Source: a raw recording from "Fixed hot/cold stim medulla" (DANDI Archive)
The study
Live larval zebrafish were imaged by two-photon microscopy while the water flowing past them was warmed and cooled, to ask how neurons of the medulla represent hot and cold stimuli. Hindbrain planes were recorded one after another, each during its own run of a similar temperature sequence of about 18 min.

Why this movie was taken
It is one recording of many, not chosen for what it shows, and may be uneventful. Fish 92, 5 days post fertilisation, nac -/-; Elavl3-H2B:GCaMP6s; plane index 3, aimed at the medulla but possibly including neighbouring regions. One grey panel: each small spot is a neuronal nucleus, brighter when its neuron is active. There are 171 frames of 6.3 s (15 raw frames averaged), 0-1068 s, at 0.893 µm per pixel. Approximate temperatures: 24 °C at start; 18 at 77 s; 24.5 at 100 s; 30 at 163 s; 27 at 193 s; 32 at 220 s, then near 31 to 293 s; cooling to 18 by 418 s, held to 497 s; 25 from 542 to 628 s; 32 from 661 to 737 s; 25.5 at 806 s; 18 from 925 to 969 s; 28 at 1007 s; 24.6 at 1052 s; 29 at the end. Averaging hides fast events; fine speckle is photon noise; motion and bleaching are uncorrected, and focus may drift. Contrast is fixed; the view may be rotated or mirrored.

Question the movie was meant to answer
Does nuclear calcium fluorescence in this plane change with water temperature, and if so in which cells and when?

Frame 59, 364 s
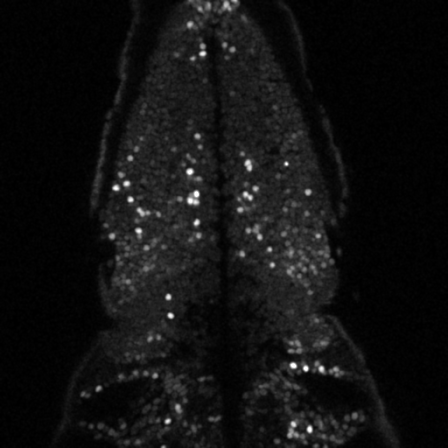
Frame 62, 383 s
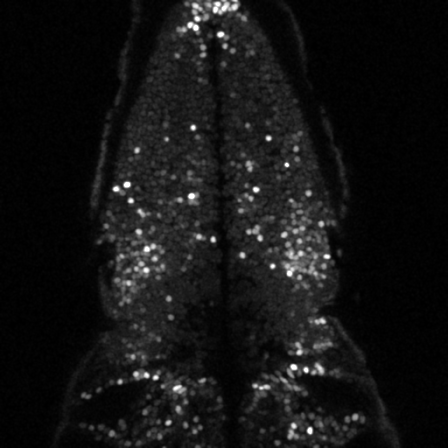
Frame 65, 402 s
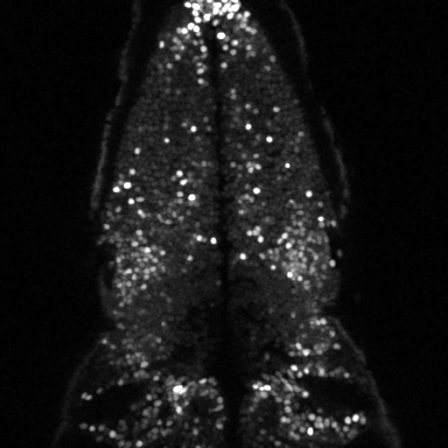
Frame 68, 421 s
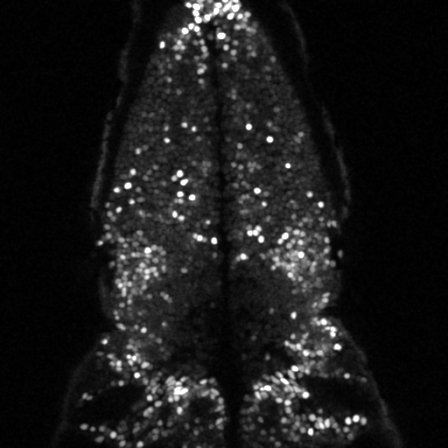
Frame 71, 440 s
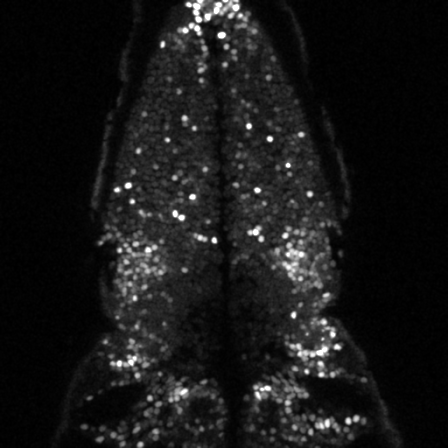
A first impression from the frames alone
A one-sided neuron pair active in heat that peaks as hot water cools back to about 25-26 °C. Frames show: one isolated nucleus is bright at 270-333 s, and it and a close neighbour are both strong at 364 s, then fade at 383 s and are nearly gone by 396 s. The same pair of positions reappears at 660 s; the main cell builds through 729-760 s, is brightest at 792-798 s, and the pair is visible at 823 s but gone by 854 s. Both strong phases fall while the water cools from above 31 °C to near 25-26 °C. The pair is not prominent in the cold. No mirror-image pair stands out. The notes mention only its decline at 383 s. Inference: it could signal relief from heat, or slowly integrate heat exposure; it is not a simple hot or cold cell.

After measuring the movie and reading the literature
Heat cell stays on while water cools
In one young zebrafish, one hindbrain nerve cell switched on in hot water and stayed on in both of two cycles until the water had cooled to about 25-23 °C, but how much of its extra brightness during cooling is real is undecided because the imaged plane shifts with temperature, and its supposed partner is a different kind of cell.

What fails first: the two nuclei are not a pair, the size of the cooling peak is not separable from a shift of the imaged plane, and the class is not above chance in this plane (6 nuclei, null maximum 12).

What is seen is one nucleus, M, in 2 of 2 heat cycles. It is dark at 24-25 °C and in cold, averages 67 and 56 units on the hot plateaus, peaks at 364 s and 797-803 s at 25-26 °C, and is gone by 401 and 847 s. Its supposed partner is silent in heat and active in the cold, and the companion at 792-798 s is a third nucleus. No mirror cell appears among 26 nuclei in this plane.

Could the recording have produced it? Averaging 15 frames, gamma and clipping cannot: the signal lasts minutes and at most four pixels saturate. The plane shift can alter its height. Quiet nuclei show that the plane depends on thermal history, and both cooling peaks share one plane (correlation 0.92; 0.26-0.29 with the 25 °C hold). On the hot plateaus M rises and dips with plane similarity, even measured on the other half of the brain (detrended r 0.81 and 0.90). Extrapolating gives 84-136 of the 156-164 units observed. The observation exceeds the 95% range in 5 of 6 comparisons, and three other focus-sensitive heat cells fell below prediction rather than above. A real boost is therefore possible, but the extrapolation is linear, from 12-16 frames, without a depth scale.

What the plane shift does not explain is the switching. At 26-29 °C on warming M is 3-6; at 28-30 °C on cooling, at similar plane similarity, it is 66-106. After the second cooling the similarity stays at its peak value while M falls to zero. Most heat cells have dropped by then (median 0.17 and 0.16 of heat level); 6 of 25 keep more than half in both cycles.

So M is a heat-driven cell that stays on into cooling. A plain delay would suffice; relief and integration are untested, because cooling was never stopped at other temperatures. In fish 94, one plane has more M-like cells than the null allows (11, maximum 8) and one equals it, but the same plane shift occurs there. The neuron itself was not found again. The record reports none of this; the nearest paper opened, PMC7318612, concerns the artefact, not the biology.

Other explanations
1) Relief signal, a true response to cooling out of heat. For: excess over focus prediction in 5 of 6 comparisons; the cell peaks near 25-26 °C in both cycles though cooling rates differ. Against: the plane similarity rises at the same moments; the persistence alone needs no relief signal. Cooling stopped at 28 or 22 °C was never given: untested. 35%.
2) Slow delay or integration of heat. For: half-off comes about 53 s and 70 s after the water passes 30 °C, and onset is late. A simple lag plus threshold would give the up/down difference. Against integration proper: the climb in constant heat and its dips at 238 and 326 s track the plane. A lag 40%; true integration of exposure 15%.
3) Whole signal a focus artefact. Against: tests 1 and 2. Below 5%.
4) Temperature dependence of indicator brightness: background changes about 12% (13.6 to 15.3; 12.2 to 13.7). Too small. Below 5%.
5) M and U as one relief pair: U is silent in heat, active in the cold. Below 5%.
6) Movement-related activity: no behaviour record; untested.

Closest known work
Nearest opened: PMC7318612 (opened in part). Axial shifts of several microns in two-photon imaging create intensity changes and false correlations. Same: the artefact class that affects M's amplitude. Differs: mouse cortex, locomotion-driven; nothing thermal.
PMC13121368 (opened in part): its discussion cites Palieri 2024 for a preoptic role in homeostatic thermal navigation in zebrafish. Same animal and topic; differs: an acoustic study with no thermal traces.
PMC10624821 (abstract only): fly thermosensory ON responses to temperature change. Differs: insect, onset.
The Haesemeyer heat-circuit paper and Palieri 2024 are leads from memory; the ids tried were not in the open collection, so they were not read. Left as possibly new: one hindbrain cell with a heat response that outlasts the heat in 2 of 2 cycles. Not shown to be absent from closed literature.

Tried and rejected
Phase correlation failed on an argument error, replaced by cross-correlation. Depth calibration against plane 0 of the same fish gave correlations of only 0.05-0.53 and no micron scale. 

Measurements against the relief reading: M-like count in the main plane within null (6 against max 12); counts within null in fish 92 plane 0; M tracks plane similarity; hysteresis on the 28 °C step and at 550-600 s cannot be tested because the plane is displaced (similarity 0.2-0.4); U active in the cold; no mirror cell; only 1 of 70 and 0 of 69 heat cells in fish 94 rise above 1.2 times in both coolings. The candidates in fish 94 show weak or mixed correlation with focus within heat, but peak when the plane similarity peaks.

